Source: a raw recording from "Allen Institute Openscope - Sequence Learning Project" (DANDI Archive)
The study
Head-fixed mice on a running wheel passively watch three 2 s natural movie clips (A, B, C) while two-photon microscopy images four visual cortical areas at two depths each. Random-order sessions precede and follow training on A-B-C. The collection was made to ask whether cortical neurons come to predict a learned sequence, and whether this is common to several areas.

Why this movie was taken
It is one random-order session with no earlier training on record, not chosen for its content. Awake female mouse 703102, 129 days, Cux2-CreERT2;Camk2a-tTA;Ai93; lateromedial visual cortex (LM), 162 µm deep, 55 min into the session. GCaMP6f in upper-layer excitatory neurons brightens when a cell fires. Left: fluorescence. Right: dF/F against each pixel's clip median, 0 to +81%; flickering speckle is noise. 142 frames, 0 to 59.32 s (about 0.42 s each, 4 raw frames averaged), 1.21 µm pixels, motion-corrected, smoothed; brief events are blurred. Onsets (s): A 2.8, 28.8, 30.8, 44.8, 46.8, 54.8; B 0.8, 4.8, 10.8, 12.8, 14.8, 20.8, 22.8, 24.8, 34.8, 40.8, 56.9, 58.9; C 6.8, 36.8, 48.8; grey -1.2, 8.8, 16.8, 18.8, 26.8, 32.8, 38.8, 42.8, 50.8, 52.8. Running (3 s means): 30 to 61 cm/s.

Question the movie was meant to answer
Which cells, if any, change in fluorescence, when, and is there any relation to the clips, grey screen or running?

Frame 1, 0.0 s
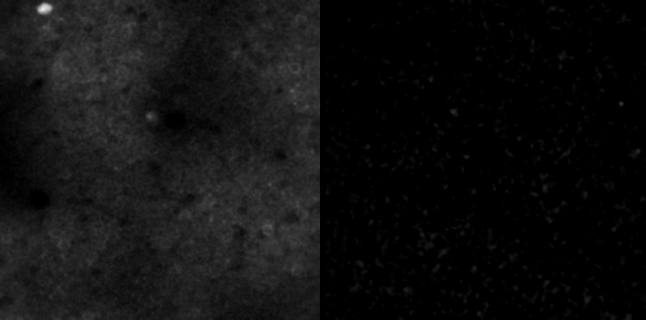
The excitatory neurons of upper layer 2/3 in LM are close to quiet here, under a grey screen 0.8 s before a B clip begins. LM is a higher visual area driven largely by V1, and these cells combine that input with local recurrent, feedback and neuromodulatory signals, the last of which often vary with running. When a cell fires, calcium enters through voltage-gated channels and GCaMP6f brightens within tens to hundreds of milliseconds, then fades over roughly a second, so brief spiking should leave a short flash.

The tissue is mostly a diffuse glow of neuropil, the intermingled dendrites and axons of labelled cells, broken by dark gaps that are probably blood vessels and unlabelled cell bodies. A few somata show as faint rings, as expected when the indicator stays out of the nucleus. One soma is far brighter than the rest, and a smaller bright one sits beside a dark, probably vascular, profile. Neither shows in dF/F, which means only that neither is above its own clip median; their brightness may reflect heavy expression or sustained calcium rather than a new event.

dF/F holds only weak speckle, with no convincing soma-sized transient. The random clip order will test whether any cell follows A, B, C, grey or running, without a trained sequence to predict.

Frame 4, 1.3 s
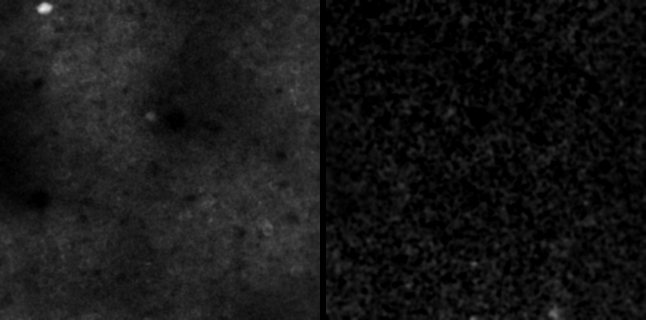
About half a second after the B clip starts, LM shows its first field-wide change: weak dF/F rises almost everywhere, while it had stayed near floor through the grey screen and the frame at clip onset. The rise is diffuse rather than cell-shaped, and in raw fluorescence it is nearly as large over the dark, probably vascular, shadows as over the tissue. Much of it is therefore probably light added across the whole field, from the screen or from out-of-focus tissue, and it cannot be read as local neuropil firing.

A few compact spots also brighten near the lower edge of the field. One, on the edge itself, is already faintly visible at 0.4 s, before B, so the clip did not start it. A smaller one appears at 0.8 s, and a larger, roughly soma-sized one is clear by 1.3 s, making it a candidate B-responsive cell. Later B onsets will test it.

The very bright soma does the opposite. In raw fluorescence it climbs slightly under grey, up to B onset, and then begins to fade, a change too small to cross its dF/F baseline.

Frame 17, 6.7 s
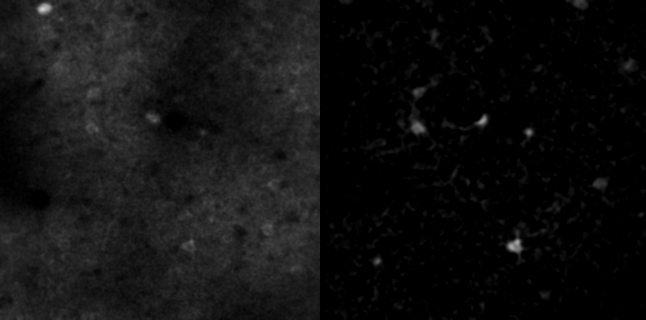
A small, particular set of LM neurons fires late in B, and it does so on both presentations. A roughly triangular soma with stubby processes, probably proximal dendrites, lights up about 2 s after each B onset, along with a small spot and a crescent hugging the dark vascular profile. The tissue does not shift in these frames, and the crescent is centred about 7 µm from the bright soma beside the vessel, so it is probably a separate, partly hidden cell. The first time A has only just started and the second time C has not, so late B imagery is the likelier driver, not the next clip. With random order, this looks sensory rather than predictive.

Other cells take earlier phases. One soma flashes strongly 1.3 s into the first B and weakly 1.1 s into the second, and a fainter cell repeats with it. The lower-edge candidate returns more strongly 0.7 s into the second B, which supports an early-B response.

During A, a triangular soma flares at 1.0 s and another, near the field's edge, at 1.4 s; each mostly fades within 0.8 s.

Two B repeats during fast running cannot exclude coincidence.

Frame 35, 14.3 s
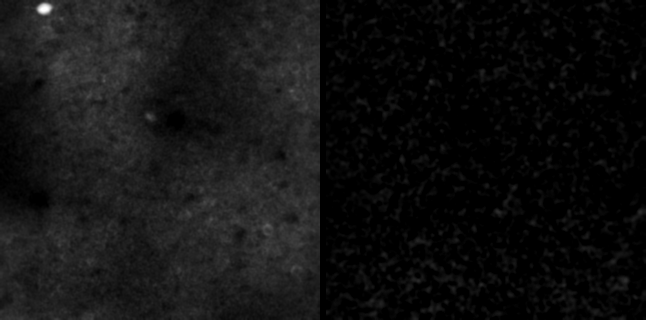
The late-B response passes a third test. The triangular soma fires again about 2.2 s after the 10.8 s B onset, with the small spot seen in its earlier response, although the crescent does not return. The clip just starting was A, then C and now B, so a response to late B imagery is the better reading. At 14.3 s, 1.5 s into the next B, it is quiet, as that timing predicts.

C recruits its own cells in turn. One soma flashes strongly 0.4 s into the clip and is gone by 1.2 s, when another flashes as a ring around a dark nucleus; that one is gone by 8.8 s.

The very bright soma has its first clear burst about half a second into grey, lighting its dendrites too. The processes fade by 10.5 s, while the soma fades over a few seconds, probably because thin dendrites clear calcium faster. The dark centre in dF/F may be signal saturation. The grey at the start brought only a slight climb, so C offset, running or spontaneous firing remain possible.

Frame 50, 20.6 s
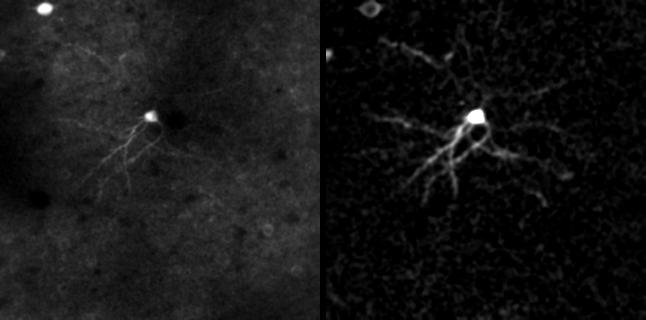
Grey recruits bursts in several neurons. The very bright soma begins a modest second transient by 18.1 s, 1.3 s into the first of two consecutive greys, and climbs again in the second. In the same frame a cell at the field's edge saturates and lights several dendrites, which are dark again by 18.5 s.

A neuron beside the dark, probably vascular, profile then bursts twice. By 18.9 s, just as one grey gives way to the next, its soma and a wide arbor are lit; the branches fade partly by 19.4 s, then refill, brighter than before, by 20.6 s, still before the next B. Backpropagating spikes probably open dendritic calcium channels; the outer branches may simply cross detection later. The earlier late-B crescent lay about 7 µm away, nearer the vessel, so it was probably another cell.

No clip is playing, so internal input, perhaps arousal or running-related, or spontaneous firing is likelier than visual drive.

The triangular late-B soma is nearly silent at 15.1 s, 2.3 s after the 12.8 s B onset, as at the end of the next B. Its response is therefore unreliable, perhaps adapting to repetition.

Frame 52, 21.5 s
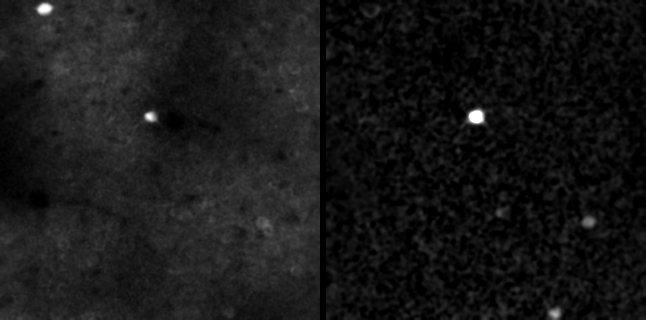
The neuron beside the probable vessel has stopped its burst, or nearly so, and its dendrites are clearing calcium. The outer branches dim sharply by 21.0 s and the proximal ones are almost gone by 21.5 s, while the soma still saturates dF/F. Thin processes have a high surface-to-volume ratio, so pumps and exchangers probably empty them faster, as suggested for the very bright soma, which is also fading. The dimmer outer branches may simply drop below detection first. The decline spans B onset at 20.8 s, but it could be the burst running out rather than suppression by the clip.

As B begins, other cells take over. One soma brightens by about 0.2 s after onset and persists; a lower-edge cell joins by 0.7 s, with a faint, roughly triangular spot. The lower-edge cell is probably the earlier candidate, which would support an early-B response. The first soma is so prompt that firing may have begun under grey.

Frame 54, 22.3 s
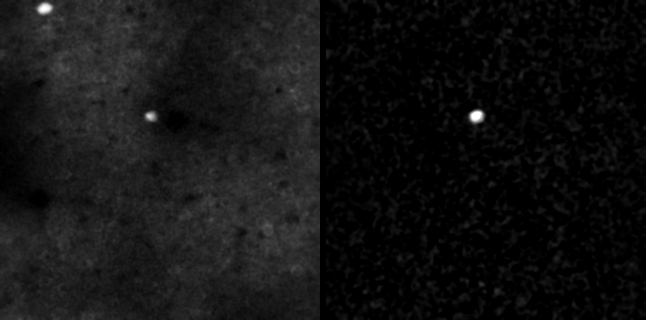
The early-B group falls silent quickly, leaving only the neuron beside the probable vessel still loaded with calcium. The soma that brightened soon after B onset and the lower-edge cell are both at or near floor by 21.9 s, 1.1 s into the clip, and the faint triangular spot follows by 22.3 s. Their modest signals suggest a few spikes each to early B imagery. The drop within one 0.4 s frame holds after the falling diffuse signal is removed, and brief flashes elsewhere in this field also lose half or more of their signal per frame, so firing simply stopped.

The vessel-side neuron has lost its proximal dendritic signal, and its soma is dimmer in raw fluorescence, though still saturating dF/F. That fits slow clearance of a large calcium load, though some continued firing is possible. The very bright soma's last faint ring has gone from dF/F, ending its grey-period transient, although its raw signal is still sinking.

No mid-B soma fires by 1.5 s, unlike in the first B, so that response also varies across trials.

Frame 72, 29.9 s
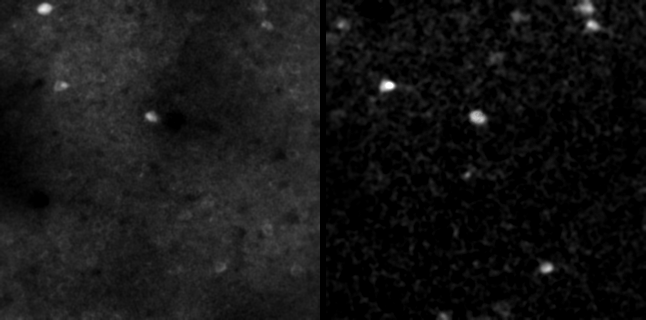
A group of LM neurons fires together 1.1 s into A, after two B clips that recruited few cells. Several separated somata, including a triangular one with a short process, are bright at 29.9 s but not at 28.6 s, just before A began. The triangular soma lies where one flared 1.0 s into the first A, so visual drive from that stretch of A is likelier than a shared state change; A repeats at 30.8 s, a direct test.

The neuron beside the probable vessel bursts again, and not only under grey: its dendrites fill at 24.4 s, 1.6 s into B, clear by 24.8 s, then fill late in the 26.8 s grey, at 28.6 s. Those branches are dark by 29.0 s, though the soma rises once more early in A. A grey-specific reading is therefore weakened, and intrinsic or network-driven bursting fits too. At 26.9 s, 2.1 s into B, the brightness sits nearer the vessel, where the late-B crescent lay, so that cell probably fired again; the triangular late-B soma is only weak.

The very bright soma climbs gradually under grey in raw fluorescence, then falls during A, a change hidden by its high dF/F baseline.

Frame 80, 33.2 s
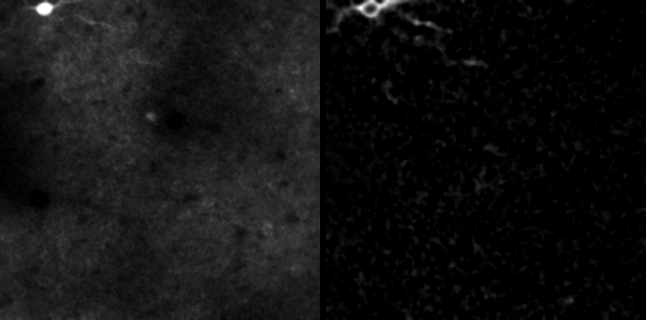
The A response repeats again: the triangular soma with the short process fires 0.8 to 1.2 s into the repeated A, close to its 1.0 and 1.1 s timing on the first two. Between presentations it had dropped near floor. A pair of somata near the field's edge and a fainter cell return at 1.2 s, whereas the lower soma is barely detectable. Visual drive from a particular stretch of A is now likelier than a shared state change, though other members of the group vary. A different soma fires 0.3 s after onset, as it did 0.1 to 0.2 s into both earlier A clips, and others flash at 0.8 s, suggesting different neurons follow different images.

The vessel-side soma clears by 32.0 s and does not burst again.

About 0.4 s into grey, the very bright soma bursts abruptly, filling dendrites that had been dark at 32.8 s. This is its third clear grey-period transient, and it follows A, not C, making C offset alone unlikely. Clip offset, internal drive or chance remain possible; the 26.8 s grey brought only a slow climb, not a burst.

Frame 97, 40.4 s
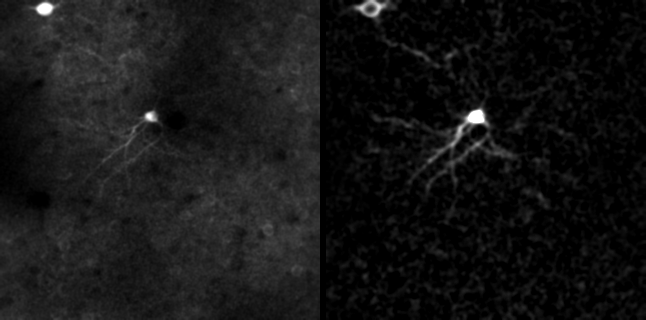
Two strongly bursting neurons are now active together under grey. By 40.0 s, 1.2 s after onset, both have fired, and by 40.4 s the vessel-side neuron saturates its soma and fills a broad dendritic arbor, while the very bright soma has its ring and nearby processes. One long branch between them could belong to either.

The very bright soma also rose again late in the previous grey: its processes cleared by 34.1 s, returned at 34.5 s, and its signal then declined through B. All its clear transients have begun under grey, which makes chance less likely. The vessel-side neuron has burst in three grey periods but also during a B, so its link is weaker. Shared disinhibition or a running-related signal could recruit both; fast running persists through clips too, so running alone explains little.

Clips recruit strong firing elsewhere. The edge cell bursts at 36.2 s, 1.4 s into B, filling several dendrites, and again 1.1 s into C. The lower-edge cell fires 0.5 s into B. A soma flashes weakly 1.1 s into C, where one flashed in the first C, and another 0.3 s after C ends.

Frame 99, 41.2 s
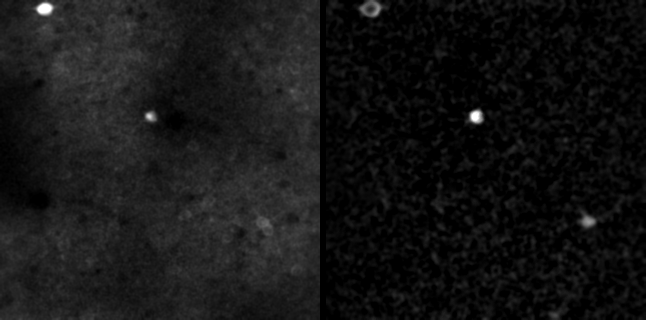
Both grey-period bursts are ending, and a different neuron fires as B begins. The vessel-side neuron loses nearly all its dendritic signal between 40.4 and 40.8 s, with only a trace of the proximal branches left, and that goes by 41.2 s. Its soma still saturates dF/F but appears rounder and smaller, as expected if the larger compartment clears calcium last. The very bright soma also loses its processes and its ring dims. The diffuse signal dips at 40.8 s, which could exaggerate the drop, but it recovers by 41.2 s while the dendrites stay dark, so clearance is real. The loss is already under way at B onset (40.8 s), so firing probably ended under grey rather than being suppressed by the clip.

About 0.4 s into B, a soma with a short process lights up, with a weaker spot at the lower edge. Both lie where the early-B cells fired after the 20.8 s onset, and fired more weakly after the 34.8 s one, so an early-B response now looks likely.

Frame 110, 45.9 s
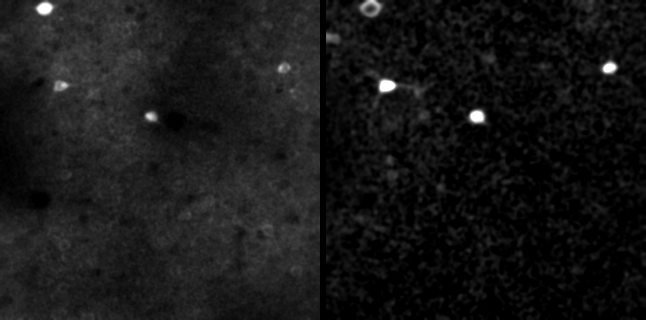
The A response holds on a fourth presentation, starting just as another joint grey-period burst fades. At 45.4 to 45.9 s, 0.6 to 1.1 s into A, the triangular soma with a short process fires in the same place as before and saturates dF/F, so visual drive from that stretch of A looks likelier still. A soma near the field's edge fires strongly with it, but it was quiet in the earlier A clips, so the accompanying cells vary. Two other somata are lit at 0.2 s; one of them has fired at this phase in every A so far.

Under grey, the very bright soma starts to rise by 43.3 s, the vessel-side neuron refills its dendrites by 43.8 s, and the very bright soma then bursts strongly. The staggered start makes a single synchronous input less likely, though shared disinhibition with different thresholds remains possible. Both clear their dendrites during A while their somata lag.

The early-B cell had gone by 42.1 s. At 42.9 s, 2.1 s into B, brightness again shifts toward the vessel, where the late-B crescent lay, while the triangular late-B soma flickers only weakly.

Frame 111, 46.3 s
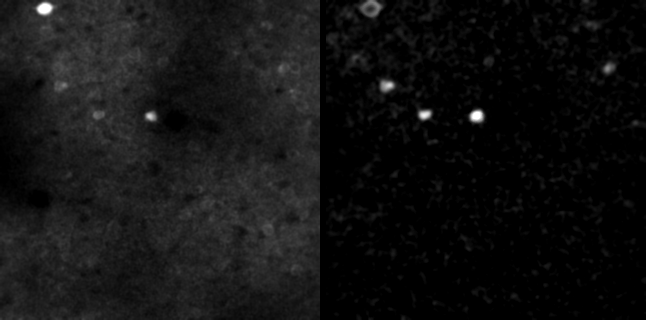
LM's activity passes from one cell to another as A moves on. The triangular A-responsive neuron has stopped firing, or nearly so: by 46.3 s, 1.5 s into the clip, its dendritic processes have dropped out and its soma has fallen below dF/F saturation, while the soma near the field's edge fades with it. Between the triangular and vessel-side neurons another soma brightens strongly, in raw fluorescence too. It was already faintly visible at 45.9 s, so its firing probably began about then and grew. Successive imagery driving differently tuned cells would produce this handover. A weaker flash in the same place 1.5 s into the 28.8 s A fits that, but most A clips lacked one; A restarts at 46.8 s, which will test whether this cell repeats.

The diffuse signal sinks in the same frame, which may exaggerate the fading, but it cannot explain the new soma. The vessel-side soma still saturates, and the very bright soma's ring dims only slightly, consistent with slow clearance of the large calcium loads left by their grey-period bursts.

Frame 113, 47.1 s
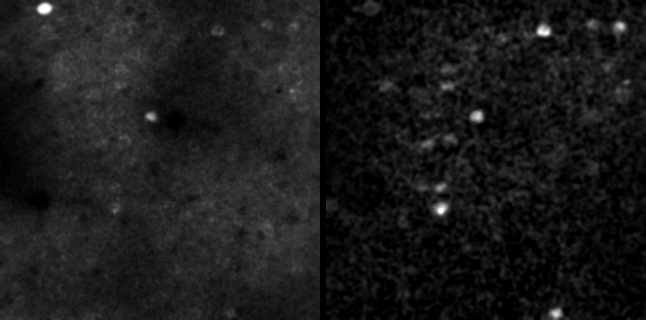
A new set of LM neurons fires within about 0.3 s of A restarting, while the cells active late in the previous A fall quiet. Several separated somata, absent at 46.7 s, are bright by 47.1 s, one showing a clear cytoplasmic ring in raw fluorescence. Some are repeats: one soma has fired 0.1 to 0.3 s into every A so far, whether B, grey or A came before, and two others fired 0.3 s into the 30.8 s A. Such speed and repetition fit feedforward drive to A's first images. The lower-edge early-B cell fires too, so part of the group may answer any scene cut. A small spot and one faint soma were already visible just before onset, so not all of this is A-driven. Diffuse dF/F rises too, probably in part stray or out-of-focus light, so only the cell-shaped signals are read as firing.

The handover soma has almost gone by 46.7 s, making its firing brief, and the triangular neuron fades. The vessel-side soma drops below saturation and the very bright soma's ring nearly disappears, despite the rising background, so their calcium really is clearing.

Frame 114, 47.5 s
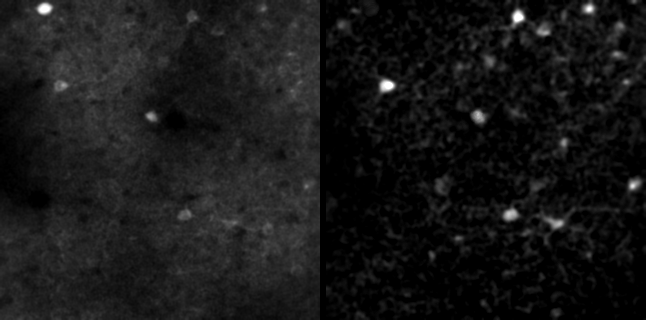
LM's activity changes hands again between 0.3 and 0.7 s into A. Most of the neurons that fired just after onset are fading: the strongest, low in the field, drops from near saturation to a faint ring, and several weaker ones vanish. A second set of widely spaced somata brightens. Two of these also stand out as new rings in raw fluorescence, and another fills a short process with a fine dendrite-like line beside it.

Such turnover fits cells tuned to successive A images, with brief firing that GCaMP6f can follow. The diffuse signal sinks too, which could exaggerate some fading, but the tissue stays in register, so movement does not explain the exchange.

A compact, roughly triangular soma, barely visible at 47.1 s, now saturates dF/F. It lies exactly where the A-responsive neuron fired before, and the phase fits, since that cell was already bright 0.6 s into two earlier A clips. This is its fifth response in five A presentations, the most reliable clip link so far. The vessel-side soma keeps clearing calcium slowly.

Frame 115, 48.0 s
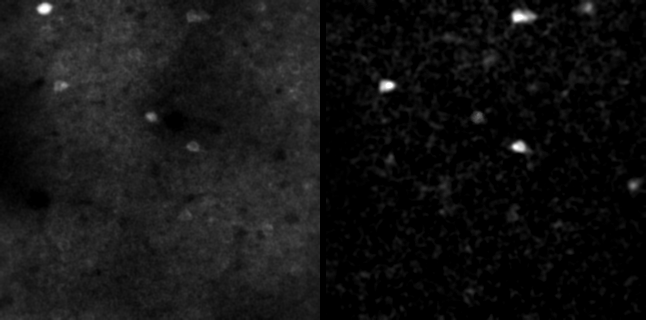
LM hands over again about 1.2 s into A, this time to fewer, stronger neurons. The triangular A-responsive neuron, bright since 0.7 s, still saturates dF/F, so its fifth response spans the same stretch of A as before. A different triangular soma with a short process, near floor at 47.5 s, now fires and shows as a new ring in raw fluorescence, so it probably fired several spikes within one frame. It lies apart from the A-responsive neuron and has not been active in earlier A clips, so it shows how variable the accompanying cells are. Near the field's edge, an already bright soma gains a lit extension, either its own dendrite or an adjoining cell.

Most of the 0.7 s set has stopped firing: one soma nearly vanishes, and the neuron with the fine dendrite-like line goes dark. Falling diffuse signal may exaggerate this, but not the new firing. The handover soma of 46.3 s, seen 1.5 s into A, is not yet testable. The vessel-side soma keeps clearing calcium.

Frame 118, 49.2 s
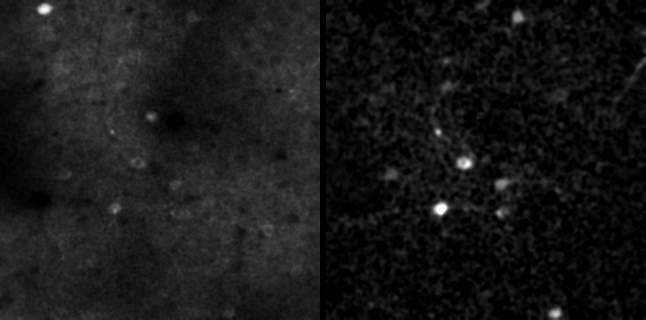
LM exchanges its active cells as A gives way to C. The triangular A neuron and the other triangular soma both dim by 48.4 s and are near floor by 48.8 s, as is the soma near the field's edge, so their firing stopped before or by C onset. The handover soma does not fire at 48.4 s, 1.6 s into A, which weakens the idea that A's imagery drove it.

By 49.2 s, 0.4 s into C, a group has fired together: one soma saturates dF/F, another forms a cytoplasmic ring, and weaker ones join nearby and at the lower edge. The ring cell also fired 0.4 s into the first C and weakly 0.6 s into the second, so it is probably driven by C's opening images. The saturating soma instead fired 0.3 s into the A just before, and the lower-edge cell early in B and A, so these two may answer the scene cut itself. A thin line with a bright bead near the ring cell is probably a dendrite, whose owner is uncertain. The edge soma also rebrightens.

The vessel-side soma has finally cleared its calcium load.

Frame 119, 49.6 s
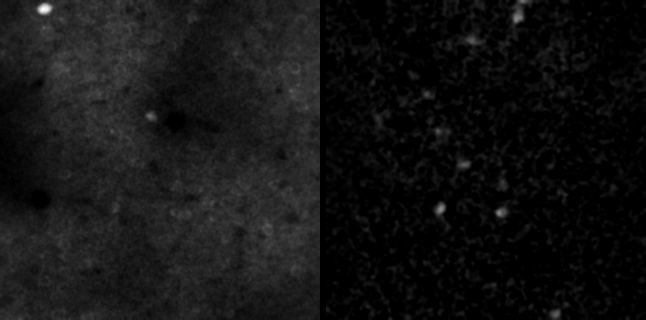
The first group of C-responsive neurons is already fading 0.8 s into the clip, so these cells probably fired only briefly to C's opening images or to the cut. The soma that saturated dF/F drops to a moderate signal, the ring cell fades to a faint patch, and the beaded dendrite nearly disappears. One neighbouring soma instead holds its signal, and the edge soma stays lit with an extension reaching the field border. These two have probably fired later or for longer. A few new spots are too weak to call a second set.

The fading cells lose half to two thirds of their signal in 0.4 s, no faster than other brief flashes in this field, so calcium clearance after firing stops is enough to explain it. The raw image dims as well, but a similar field-wide fall followed the opening of both earlier C clips, and the tissue stays in register, so axial movement need not be invoked.

The edge soma was also active during A, so it is not specific to C.

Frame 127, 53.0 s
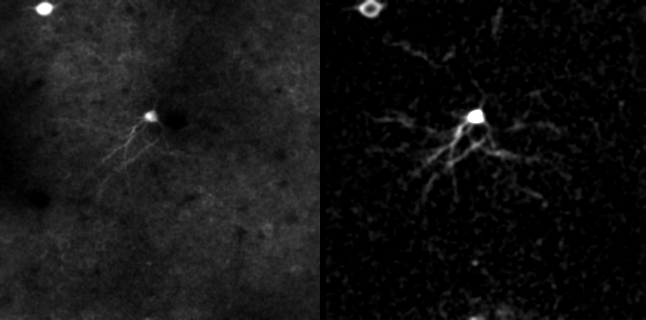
Once C ends, LM's visually driven firing gives way to staggered bursts in the same two neurons as before. The opening-C group is nearly dark by 50.1 s, when one soma flashes 1.3 s into the clip. It lies where a soma flashed 1.2 s into the first C and weakly 1.1 s into the second, so this cell has followed the same stretch of C on all three presentations.

About 0.5 s into grey, the very bright soma fires an abrupt burst that fills long dendrites; they largely clear within 0.4 s, while its somatic ring lingers. Every burst of this cell so far has begun under grey, strengthening that link. The vessel-side neuron lights its soma and proximal dendrites only at 52.6 s, then saturates its soma and fills a broad arbor by 53.0 s. The very bright soma also began to rise first near 18 and 43 s, so it may lead when both fire; a common signal reaching different thresholds is a plausible guess.

A faint branch between them appears while the very bright neuron's own dendrites are dark, so it probably belongs to the vessel-side neuron. A lower-edge cell also brightens.

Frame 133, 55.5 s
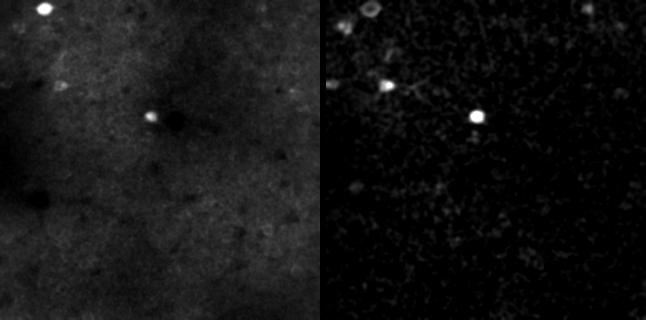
The vessel-side neuron's burst ends under grey, before A, so the clip did not suppress it. Its dendrites stay loaded through 53.9 s, the outer ones already dimming, then collapse to a proximal trace by 54.3 s and go dark by 54.7 s. That suggests about a second of repeated firing, then an abrupt stop, with the saturated soma clearing last. The faint branch toward the very bright neuron vanishes with this arbor, supporting my attribution. The very bright soma's ring fades slowly.

A then recruits LM in two waves, as in the 46.8 s presentation. Several separated somata light up by 55.1 s, 0.3 s after onset, among them the soma that has fired early in every A, and mostly dim by 55.5 s, when a different group fires. Its strongest newly active cell, visible in raw fluorescence with a fine dendritic line beside it, is the triangular A neuron, in its usual place and 0.7 s into the clip. It has now fired on all six A presentations, so visual drive by that stretch of A is well supported, while its companions vary.

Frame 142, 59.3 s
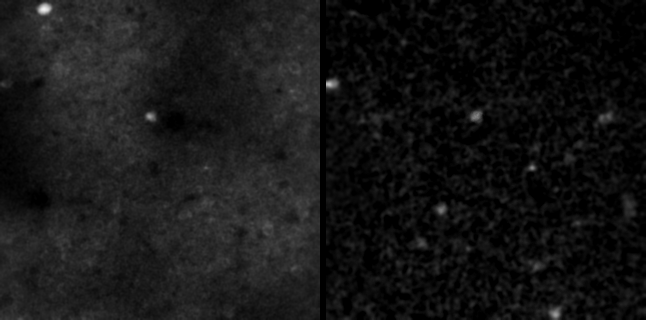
The triangular A neuron's sixth response peaks at 56.0 s, 1.2 s into A, and is still fading at 56.4 s, completing a response to every A in this recording.

A weak late-B response returns at the end of the B that began at 56.9 s. By 58.9 s, about 2 s into that clip, the triangular late-B soma flashes modestly, its strongest since the third B, and it is gone by 59.3 s. A brighter triangular soma nearer the field's edge fires beside it in time, already lit at 58.5 s; this is a different cell, not seen late in earlier B clips. The vessel-side soma rebrightens slightly without dendrites, centred on its own soma rather than on the crescent's place, so the crescent cell does not return.

Early in B, a soma near the lower edge fires strongly at 0.3 s but does not return in the next B. Its neighbour on the edge does, as after most B onsets, alongside a soma at the field's side.

Overall, clip-timed firing is sparse, with a few dependable cells among variable ones, and the strongest bursts favour grey. Continuous fast running leaves no rest for comparison, and one random-order session cannot show sequence prediction.

